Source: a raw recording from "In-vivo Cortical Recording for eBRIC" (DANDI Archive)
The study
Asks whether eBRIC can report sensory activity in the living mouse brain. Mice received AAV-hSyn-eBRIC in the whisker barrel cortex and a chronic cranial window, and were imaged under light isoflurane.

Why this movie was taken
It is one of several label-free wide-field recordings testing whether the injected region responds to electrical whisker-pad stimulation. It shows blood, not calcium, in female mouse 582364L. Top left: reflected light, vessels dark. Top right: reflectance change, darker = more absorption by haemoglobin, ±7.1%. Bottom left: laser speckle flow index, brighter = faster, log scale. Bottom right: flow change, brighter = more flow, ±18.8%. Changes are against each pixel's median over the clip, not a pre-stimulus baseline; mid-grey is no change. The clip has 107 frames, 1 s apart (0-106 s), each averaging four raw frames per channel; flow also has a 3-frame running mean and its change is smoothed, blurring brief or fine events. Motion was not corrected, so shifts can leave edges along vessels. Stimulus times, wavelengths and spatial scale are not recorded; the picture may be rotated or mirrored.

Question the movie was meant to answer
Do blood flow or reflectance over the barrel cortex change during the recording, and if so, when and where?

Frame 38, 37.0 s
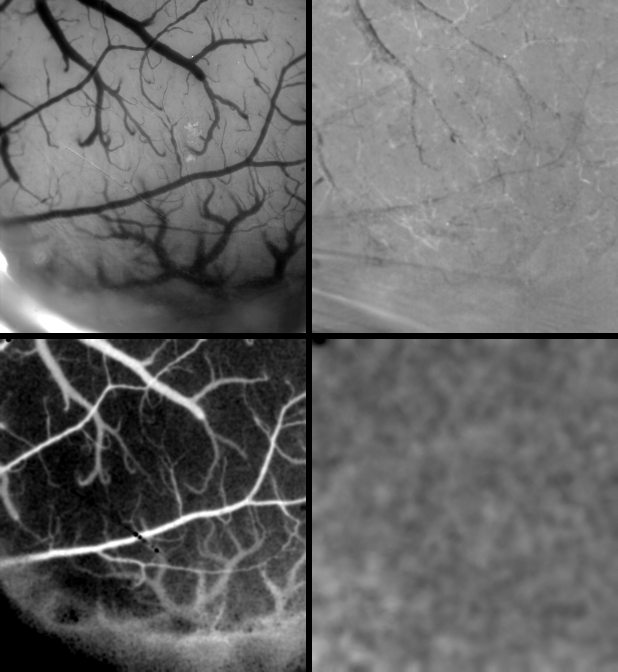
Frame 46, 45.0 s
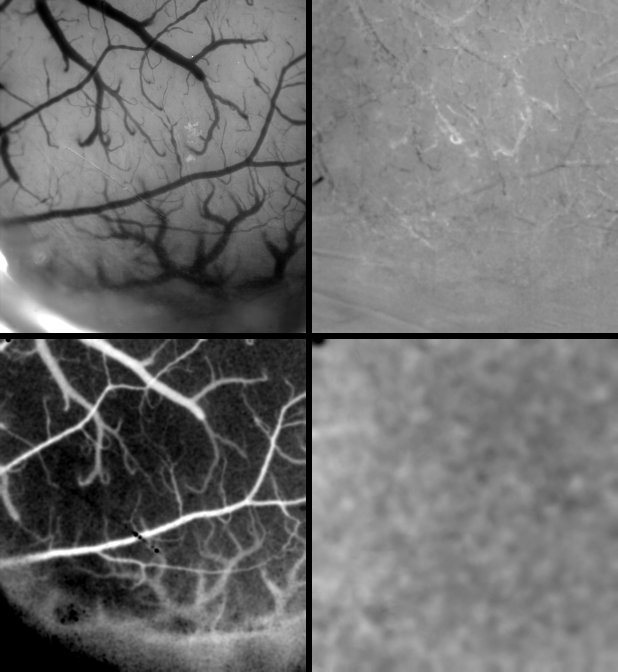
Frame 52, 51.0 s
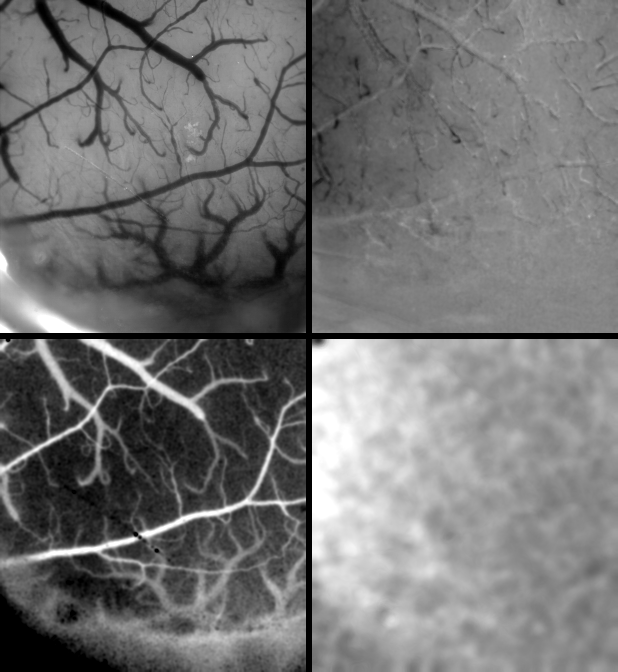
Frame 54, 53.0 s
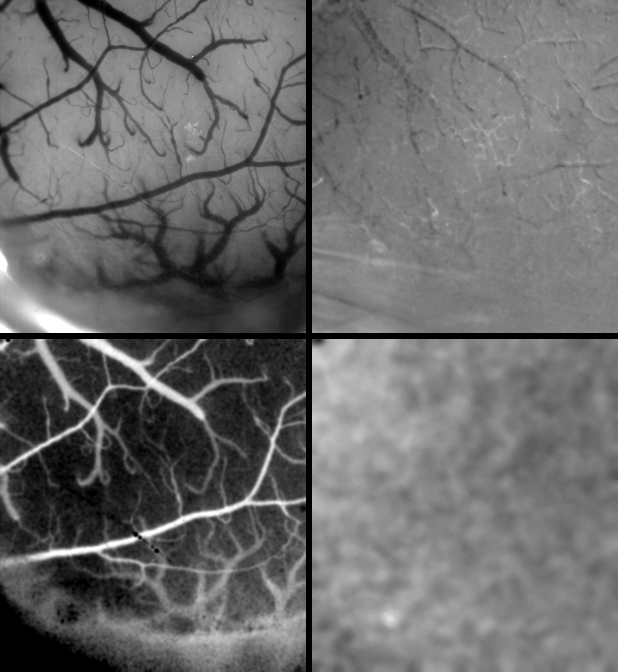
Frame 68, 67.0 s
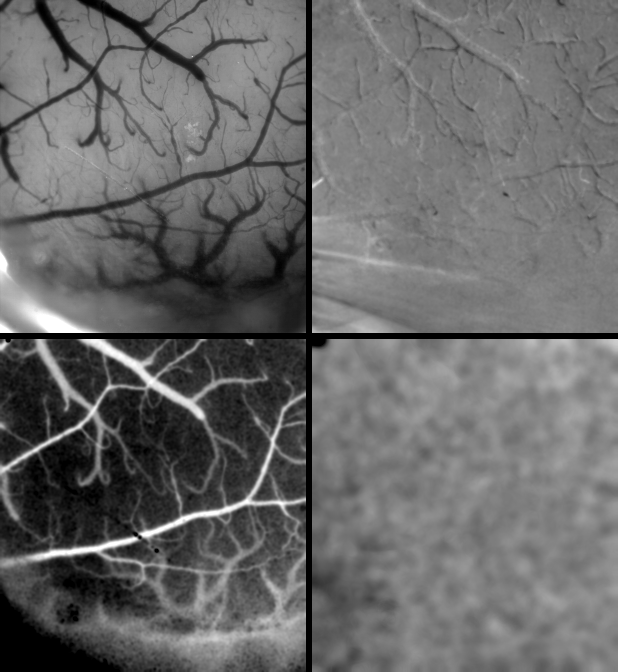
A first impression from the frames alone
A one-sided hyperaemic burst starts and clears within about four seconds, with its focus apparently beyond the window edge. Seen: at 51 s flow saturates the display along the left margin and falls smoothly toward the right. At 52 s the upper-left corner is also saturated, and by 53 s only an upper-left remnant is left. Tissue absorption deepens over the same area by about 4%, with no running mean on that signal, and the cortex is almost still. No other rise is this steep or this lateralised. Established: local neurovascular coupling gives fast focal hyperaemia. Spreading depolarisation travels in mm/min and lasts far longer, so it does not fit. Inference: a focal spontaneous burst or a stimulus response centred outside the field; the apparent drift of the maximum from mid-left to upper-left could be a spreading source. This is the best candidate for a discrete event.

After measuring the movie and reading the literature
Brief one-sided blood-flow surge in mouse cortex
Once in a 107-second recording, blood flow and blood content rose for about three seconds on the left of a mouse brain window while the right side hardly changed; the event is real, but whether it was spontaneous or caused by a whisker stimulus cannot be tested here.

What caused this surge cannot be tested: the recording has no stimulus times, neural signal or behaviour. That the surge happened is clear, once, in one of three movies.

Between 50 and 53 s the left side of the window filled briefly with faster and more abundant blood. Left-margin flow rose from about -1% to +16% of its clip median and returned by 54 s, while the right side stayed below 2.5%. Left reflectance fell 4.7% over the same seconds. The two maps mirror each other at r = -0.98 and are strongest at the left edge. Speckle contrast and absorption agreeing, with motion of 0.06 pixel or less and non-tissue brightness changing by about 1% or less, argues against artefact.

Processing did not create it. Reflectance has no running mean, and the left panels, which use no median reference, show the same excursion. The running mean does broaden flow, display clipping trims its peak, and one-second excerpting hides the true onset.

How unusual is it? It is the largest left-right excursion, 1.5-1.6 times the next in this movie, and twice the asymmetry of either other movie. But its shape is ordinary: 6 of 88 other four-second changes in the movie resemble its map at r of at least 0.9, and 6 resemble its inverse. The rise at 16-17 s is thus a relative, not proof of a fixed source. Its duration is also ordinary.

Two ideas of mine failed. A left-weighted family of rises is mostly selection: left exceeds right in 9 of 9 rises chosen on the left, but 5 of 9 chosen on the right, and 6 of 12 and 9 of 16 whole-field rises in the other movies. Timing to a 6.85-s rhythm fits left flow well, but it was found after looking, fails in left reflectance, upper-left flow and right flow, and is absent from the other movies.

I therefore favour a large spontaneous regional fluctuation (about 0.6), with an evoked response centred off the field close enough to remain open (about 0.34). The suggested spread to the upper left is within noise. Spreading depolarisation does not fit a four-second course.

The paper's text does not report the event; Figure 4C, a stimulation map, could not be viewed. Vasomotion, burst-driven and whisker-evoked hyperaemia are already separated in rat whisker cortex (PMC12715225), and spontaneous patterned haemodynamic events are described in mice (PMC6284571). What remains is one well-measured example without a known cause. The stimulator log would decide.

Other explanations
1. Whisker-pad stimulus response centred left of the field (about 0.34). For: session purpose; regional coupled hyperaemia; the largest excursion by 1.5 times. Against, weakly: occurs once, with no repeat of this size in three movies. Its 3.5 s duration would be short for the 5-s trains, but those are stated for bioluminescence only; the speckle protocol is not stated, so this is not a test. A 13.7-s schedule matches 8 of 10 left peaks (all but 10 and 51 s), but that period was found after looking and would exclude this event.
2. Vasomotion alone, one large cycle (within the 0.6). For: 0.14 Hz spectral peak; ten left flow peaks near multiples of 6.85 s (R 0.96, 0 of 498 surrogates). Against: post hoc; significant-looking in left flow and marginal in middle flow (p 0.04), not in upper-left flow (0.23), right flow (0.058) or left reflectance (0.10), nor in either other movie; 5-SD excess.
3. Twitch or arousal (within the 0.6): no brain shift, but no behavioural record.
4. Illumination, motion, splice or processing artefact (0.04). Against: checks. Small steps near x 104-116 and y 208-214 may be vessel borders or video blocks.
5. Spreading depolarisation (<0.02): over in about 4 s, no propagation beyond noise.
6. Spreading source: not supported.

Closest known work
Nearest: PMC12715225 (opened, passages): anaesthetised rat whisker and motor cortex; separates ~0.1 Hz vasomotion, blood-volume peaks driven by neural bursts, and whisker-evoked responses. Same: spontaneous second-scale cortical hyperaemia. Differs: rat, urethane, electrophysiology. Left as new: only one uncaused example in mouse with speckle flow and reflectance together.
PMC6284571 (opened): anaesthetised mice; transient neuronal coactivations become spatially similar haemodynamic ones. Differs: calcium imaging, no speckle flow.
PMC12361817 (opened): awake mouse speckle imaging, transient patchy vasomotion. Differs: awake, mainly arterial walls.
PMC7835516 (opened): isoflurane bursts with shifting focal onset in rat; calcium, cortex-wide within 100 ms, deeper anaesthesia.
PMC8504408 (opened): burst-coupled flow and oxygen rises in isoflurane rats, point probes.
PMC4922613 (opened): local and global haemodynamics, awake mouse.
PMC12180670 and PMC5648115 (opened): background.
PMC3020581: could not be opened.

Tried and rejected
Left-weighted family: rejected as mostly peak-selection bias. Specific twin at 16-17 s: weakened, because similar maps are common. Strict 6.85- or 13.7-s timing: post hoc, not general. Motion, illumination, repeated frames: none found. Spread to the upper left: left-side timing differences of about 0.3 s, contrast within background. Vessel calibre: changes of a few percent or less, not interpretable. Exponential space constant: negative offset, not used. Running mean as source: no, reflectance has none and agrees with flow (r 0.90, and 0.88 without the event). A check crashed midway; its first part is used and a check completes it.

